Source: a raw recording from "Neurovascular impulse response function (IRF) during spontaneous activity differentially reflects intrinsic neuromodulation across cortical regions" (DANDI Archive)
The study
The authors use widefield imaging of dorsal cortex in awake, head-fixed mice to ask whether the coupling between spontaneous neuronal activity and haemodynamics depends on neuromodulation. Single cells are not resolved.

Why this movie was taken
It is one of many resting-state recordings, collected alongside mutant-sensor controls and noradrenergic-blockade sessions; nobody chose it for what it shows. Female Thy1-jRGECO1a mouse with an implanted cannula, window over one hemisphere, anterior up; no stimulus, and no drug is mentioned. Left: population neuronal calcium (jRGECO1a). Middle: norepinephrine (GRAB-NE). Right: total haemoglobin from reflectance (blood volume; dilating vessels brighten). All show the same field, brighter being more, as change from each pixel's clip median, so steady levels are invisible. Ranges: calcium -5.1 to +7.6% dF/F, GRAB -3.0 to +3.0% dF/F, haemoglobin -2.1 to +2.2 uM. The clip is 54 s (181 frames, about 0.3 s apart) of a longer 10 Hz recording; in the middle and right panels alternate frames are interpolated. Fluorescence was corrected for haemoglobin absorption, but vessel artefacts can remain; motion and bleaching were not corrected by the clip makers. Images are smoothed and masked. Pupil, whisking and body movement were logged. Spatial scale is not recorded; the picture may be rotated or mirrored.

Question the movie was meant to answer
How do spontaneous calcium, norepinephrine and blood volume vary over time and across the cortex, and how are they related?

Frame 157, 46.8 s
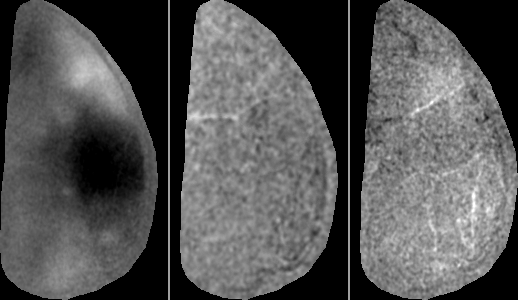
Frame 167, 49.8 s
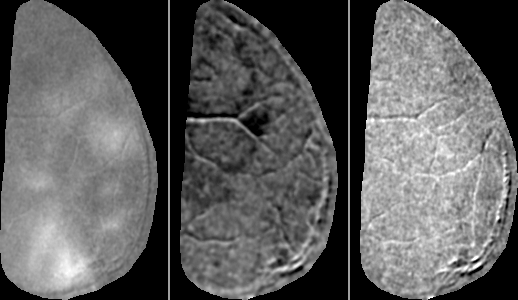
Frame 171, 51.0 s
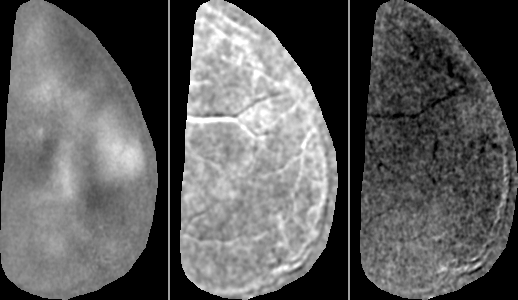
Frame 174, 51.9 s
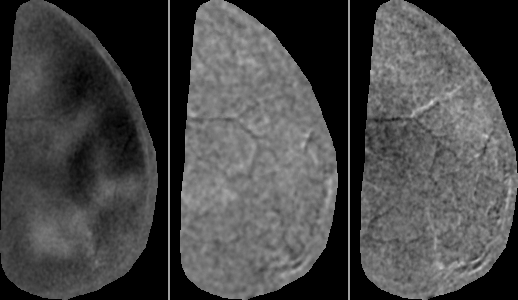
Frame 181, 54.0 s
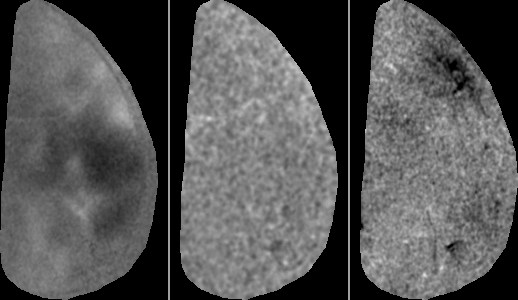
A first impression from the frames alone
Two neighbouring lateral territories alternate: when one is active the other is silent. Seen: at 46.8 s anterolateral cortex is active and lateral cortex deeply silent. At 47.7 s lateral cortex fires and anterolateral cortex does not. At 52.2 s anterolateral cortex is deeply silent and lateral cortex active. At 54.0 s the relation is reversed again. A similar split appears at 16.8 s. They do join in one band at 4.5, 18.3 and 23.1 s, so this is a mode, not a rule. Inference: adjacent body-map or sensory-motor zones (perhaps mouth/forelimb against whisker) may switch between shared drive and reciprocal inhibition.

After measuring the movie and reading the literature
Neighbouring cortex patches only seem to alternate
In one 54-second recording of a resting mouse, two neighbouring patches of the side of the cortex sometimes look like opposites, but they do so less often than two unrelated patches would, and overall they rise and fall weakly together.

What could not be tested comes first: the full-rate recording, atlas identity, limb or mouth movement, and inhibition itself. The source paper was not found.

The first reader saw two neighbouring patches of cortex, one anterolateral and one behind it, trade places. The frames are as described: +3.7% against -5.1% at 46.8 s, -4.2% against +1.5% at 52.2 s, +1.9% against -2.9% at 54.0 s. These are large, smooth, bounded signals.

They do not show alternation. Only 13 of 181 frames are strongly opposed, while 35 of 181 have both patches high or both low. Sliding one trace against the other, which removes any relation, gives about 21 opposed frames, so opposition is rarer than chance. The overall correlation is +0.27 (95% CI 0.10 to 0.44), and none of 40 shifted placements made it zero or negative. Inside the named window both patches fire together at 50.4 s.

The other calcium movies agree. In 7 of 7 territory pairs from 5 movies (3 mice) correlation is positive and opposed frames are fewer than for unrelated traces.

Some measurements lean the reader's way. The last 7.5 s has r=-0.20, the lowest of the coarse grid pairs in that stretch; yet it was picked after looking, rests on two troughs, and the clip's lowest such window has p=0.087. Coupling also varies over time more than phase surrogates predict after the cortex-wide mean is removed (p=0.005 to 0.01). Shuffling blocks while keeping the pairing removes this in the main movie (p=0.115 raw, 0.155 mean-removed) but not in 16137798 nor in one hemisphere each of the bilateral mice. Weakly varying coupling is therefore open. The windowed test always found injected switching as large as the signal, but half as large only in 38% of runs; the opposed-frame count against phase surrogates is weaker still.

How the movie was made matters. Only every third 10 Hz frame is shown, and the lateral patch has almost no memory between displayed frames (autocorrelation 0.09), so fast activity may be aliased into apparent switching. Still frames favour contrasts. Removing the global mean, which the reader's own test required, takes the correlation to about zero and makes negative windows common.

The ordinary account is two weakly coupled territories with a shared component and their own brief events. The nearest paper opened, PMC10592480, already describes anterior lateral cortex desynchronising from other regions at rest. Nothing demonstrated here is new.

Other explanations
1. Time-varying coupling: real epochs of stronger and weaker (briefly negative) coupling. For: the tests just listed. Against: main-movie block shuffle p=0.115 and 0.155; the product of the two signals does not follow whisking or body movement (r=0.05, 0.06; 27 two-second bins). About 15%; compatible with the best explanation except for its assumption of constant coupling.

2. Reciprocal inhibition or mode switching, the reader's reading. For: tail r=-0.20. Against: opposed frames rarer than for unrelated traces in 7 of 7 pairs; in L's deepest tenth AL is also low (-0.44 SD), in L's highest tenth AL is high (+0.35 SD), likewise with AL as reference (-0.23, +0.41); no clear negative lag peak. Inhibition itself cannot be seen by this imaging. About 3%.

3. Artefact behind the snapshots. Haemoglobin: local calcium-haemoglobin correlation stays within -0.11 to +0.13 over the lags tried (-0.16, -0.17 on alternate frames). Movement: a vessel-edge contrast proxy is slightly lower, not higher, in opposed frames (9.4 vs 10.4, p=0.04); this is only a proxy, no registration was done. About 2%. Display excerpting is relevant to the alternation: subtracting each pixel's clip median does not alter correlations; taking every third 10 Hz frame can alias fast activity and make sequences look like switching, which cannot be tested here; choosing still frames favours striking contrasts; global-mean removal manufactures negative values (raw grid minimum +0.04).

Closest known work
PMC10592480 (passages opened), the nearest: widefield neural imaging in awake mice; 10 s moving-window correlation maps change with behaviour; anterior lateral frontal cortex desynchronises from posterior regions in sustained rest, with strongly varying activity in anterior lateral frontal, lateral somatosensory and visual cortex. Same: regional independence at rest, windowed coupling. Differs: contrast is with posterior cortex and tied to locomotion and rest, not two adjacent lateral patches.
PMC13345138 (passages opened): voltage imaging, co-activation patterns with state and anti-state pairs, anterior-posterior anticorrelation; static connectivity used global-signal-regressed data. Differs: voltage, large networks.
PMC5328594 (passages opened): spontaneous cortical motifs linked to single-neuron spikes. Differs: no opposition of these territories seen in the passages read.
PMC4923135 (abstract opening only): human fMRI; says global signal regression may introduce spurious negative correlations.
Left as new: nothing demonstrated; only the untested possibility of time-varying coupling for this pair.

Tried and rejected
Lead-lag: peak at zero lag (0.27), 0.12 and 0.04 one frame either side, no rebound. AL around L peaks and troughs has L's sign at zero lag, 15 peaks and 8 troughs. Behaviour: L minus AL shows r=-0.01 with whisking, -0.07 with body movement; the size of the difference gave r=-0.53 with whisking over 27 bins, one of 12 unplanned tests, not pursued. Equal-distance comparison: raw r=0.27 is low among pairs of similar separation (5th to 25th percentile 0.24 to 0.35), so the pair is weakly coupled, not opposed. ROI jitter in other movies: no placement had r<=0; excess opposed frames at p<0.05 in 0 to 11% of placements in five pairs besides the main one, but 29% in the left side of 16137883. ROIs in other movies were placed by eye, not by atlas.

